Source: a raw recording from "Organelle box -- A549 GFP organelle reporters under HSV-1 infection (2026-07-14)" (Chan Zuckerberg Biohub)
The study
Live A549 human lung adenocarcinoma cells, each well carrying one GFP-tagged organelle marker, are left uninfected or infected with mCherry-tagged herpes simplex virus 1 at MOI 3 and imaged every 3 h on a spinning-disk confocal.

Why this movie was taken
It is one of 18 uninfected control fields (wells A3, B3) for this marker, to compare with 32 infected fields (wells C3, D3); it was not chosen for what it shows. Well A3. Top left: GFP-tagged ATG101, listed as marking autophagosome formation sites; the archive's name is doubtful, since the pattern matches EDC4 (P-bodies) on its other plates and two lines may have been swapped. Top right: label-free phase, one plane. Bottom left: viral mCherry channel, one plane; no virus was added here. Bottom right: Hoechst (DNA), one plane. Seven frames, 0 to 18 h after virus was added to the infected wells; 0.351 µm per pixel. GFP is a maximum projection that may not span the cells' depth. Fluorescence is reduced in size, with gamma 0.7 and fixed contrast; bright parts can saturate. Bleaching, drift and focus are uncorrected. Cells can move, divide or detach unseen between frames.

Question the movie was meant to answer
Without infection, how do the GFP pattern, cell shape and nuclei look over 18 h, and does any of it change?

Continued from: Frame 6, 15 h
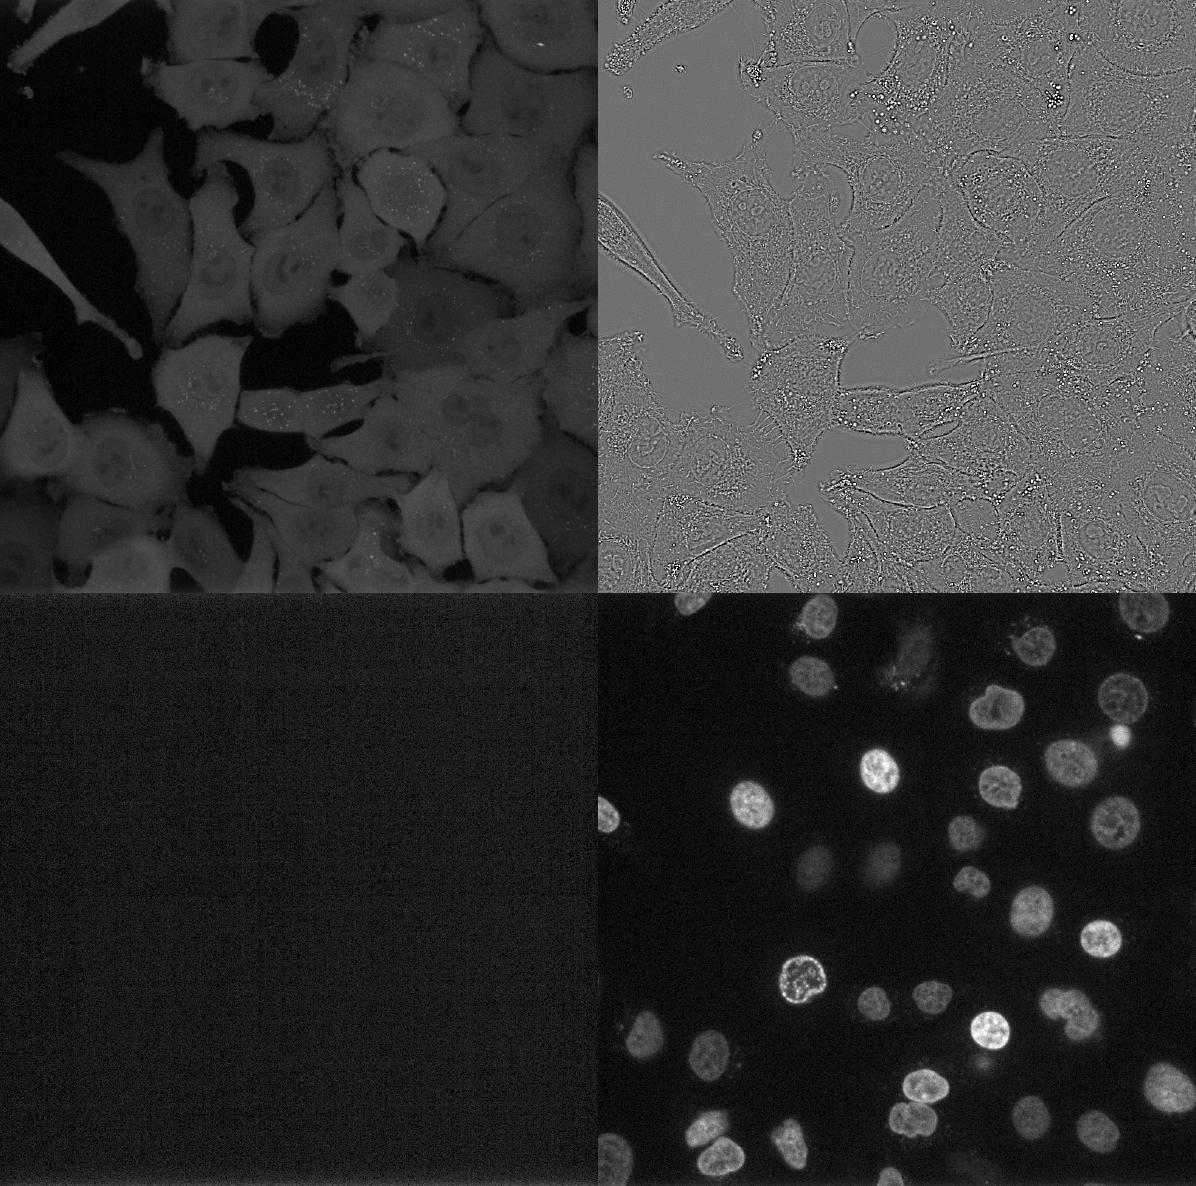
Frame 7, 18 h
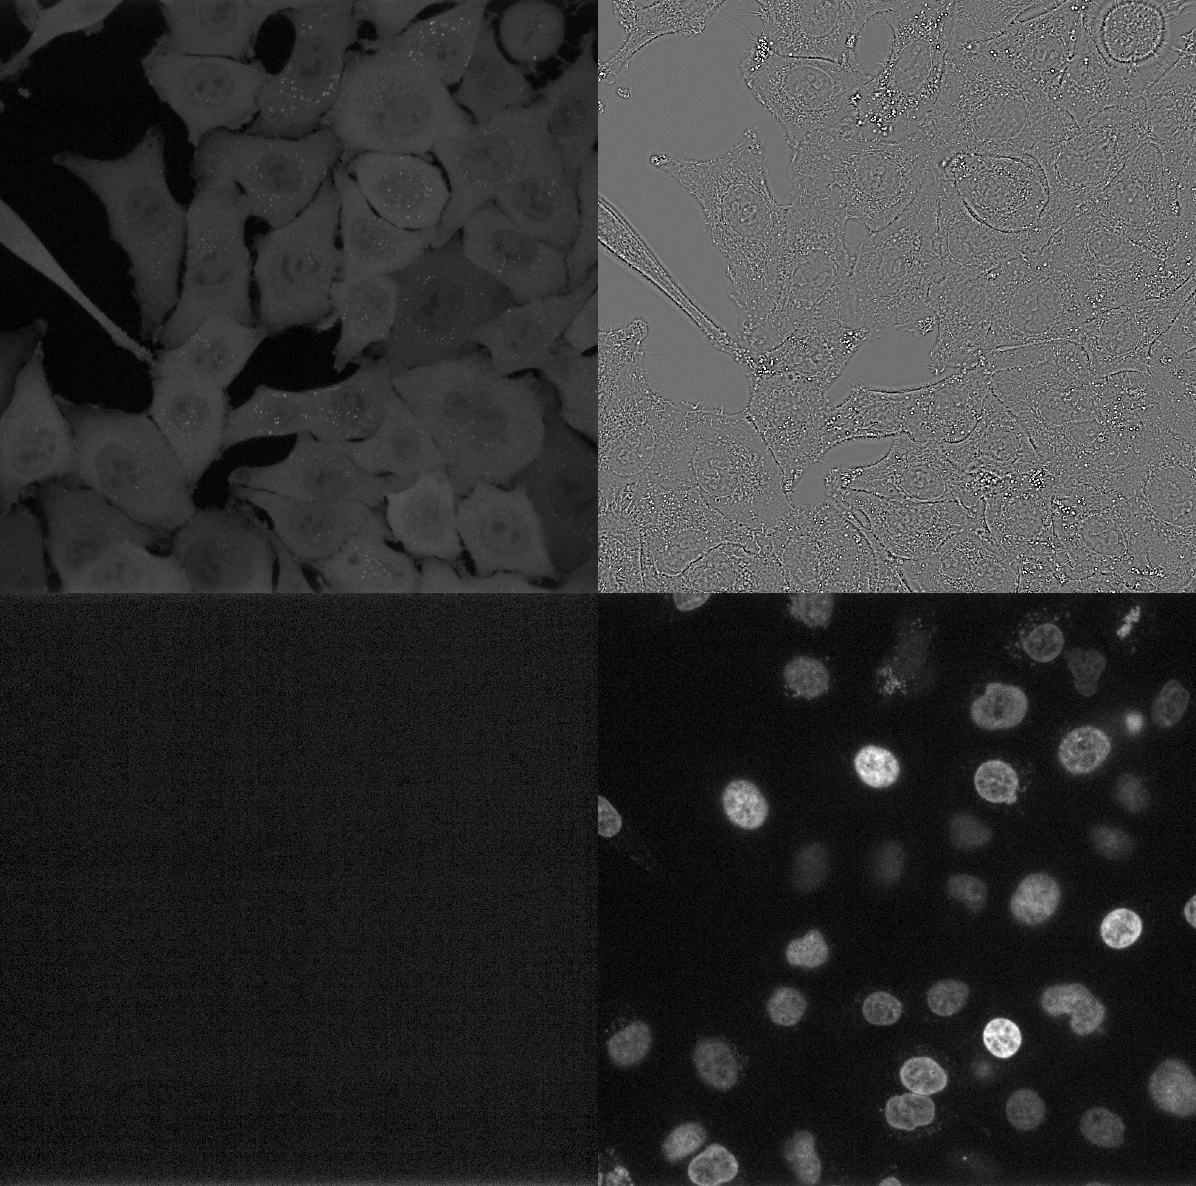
The cell judged to be in prophase has completed mitosis: two nuclei in two adjoining, spread cells replace its threaded chromatin, ruling out apoptosis there. Near the right edge, one large nucleus has been replaced by a smaller, dimmer pair in separate cells, and another above it has probably divided too, since two separated nuclei now flank its former position. In the upper corner, a cell has rounded up with its chromatin in a narrow, uneven bar, probably metaphase seen edge-on. It shows few clear GFP puncta, unlike the earlier mitotic cell, so mitosis has no uniform puncta pattern here.

The lower spindle's daughters have larger nuclei and keep their puncta. Hoechst-positive granules now surround more nuclei, probably from dye accumulating in lysosomes.

Over 18 h, division and spreading have raised cell cover from about half the field to about 85%. Puncta still differ between cells, but their density relative to diffuse GFP is now the lowest of the series, well under half its 0 h value; most of that fall came in the first 3 h, with a small rise around 12 h. mCherry stays at background. Infected wells should therefore be compared at matched times, with cell-cycle stage and density in mind.

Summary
Uninfected A549 cells attach, crawl and divide, and here they progressively fill bare substrate, from about 50% cell cover at 0 h to about 85% at 18 h. At 0 h, many were spindles bordering wide gaps. By 6 h one cell had withdrawn its tail and moved its nucleus about 21 µm, and by 9 h another had spread broadly, consistent with actin-driven protrusion and adhesion, though neither actin nor adhesion proteins were imaged.

One division was evident by 3 h, two more by 9 h and one in the centre by 12 h. At 12 h the lower spindle rounded up with condensed chromatin; by 15 h it held two nuclei, and two more divisions appeared. The threaded nucleus at 15 h had become two by 18 h, when another pair replaced a right-edge nucleus, a cell above it had probably divided, and a further cell was in mitosis. Daughters reflattened and their nuclei enlarged, as expected in G1.

The GFP protein stayed largely diffuse, with puncta varying between cells but most frequent at 0 h. Whether they report ULK1-complex assembly at autophagosome initiation sites or mRNA condensation in P-bodies remains unresolved.

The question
Partly answered. Cell shape and density clearly change: spindles at 0 h give way to broader, crowded cells by 15–18 h. Most nuclei remain intact, but about ten divisions by 18 h, one of them only probable, add small daughter nuclei, and condensed chromatin in dividing or about-to-divide cells appears at 12, 15 and 18 h. mCherry stays at background.

The GFP pattern also changes without virus. Puncta density relative to diffuse GFP falls by more than half in the first 3 h, stays low with a small rise around 12 h, and is lowest at 18 h. Two other uninfected fields, one in another well, also fall early and stay well below 0 h, so the 0 h frame is a poor baseline for infected wells. Diffuse GFP dips by about a third to 6 h and recovers by 9 h, so bleaching alone cannot explain it. Recovery from handling, focus and cell flattening could contribute, and the marker's identity is doubtful. Three fields cannot define the control range; the rest are needed.

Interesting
1. Four compact, Hoechst-bright nuclei stay single from 0 to 18 h, while most dividing cells began with dimmer DNA. Yet all four enlarged by roughly a third to two thirds, and a fifth bright nucleus divided by 15 h, so arrest is not shown. Bright cells may cycle more slowly, or retain more dye through weaker efflux; A549 cells include a small Hoechst-excluding fraction with raised ABCG2 mRNA (PMC5354815). Moderately sure of the pattern, unsure of cause. Test with a FUCCI reporter, an ABCG2 inhibitor and a dye-free histone marker.

2. The lower spindle is puncta-rich at 0 h, still has puncta in mitosis at 12 h, and its daughters keep puncta at 18 h. Puncta abundance may be inherited, perhaps through expression level. That would be unlike P-bodies in other human cells, which dissolve in mitosis and show no memory of number between mother and daughters (PMC3534667). Low confidence from one lineage. Test by minute-scale tracking, with DDX6 and WIPI2 co-staining to identify the puncta.

3. A bright, rod-like GFP structure persists in an upper-corner cell through 15 h, dimming late; at 18 h, when that corner cell has rounded for mitosis, only a much fainter spot lies at its edge. Such persistence suggests an aggregate or autofluorescent particle more than a transient initiation site. At 15 h a bright Hoechst-channel spot lies exactly on it, which favours autofluorescence or a dye-binding particle. Low to moderate confidence; test with spectral imaging, an undyed control and p62 staining.

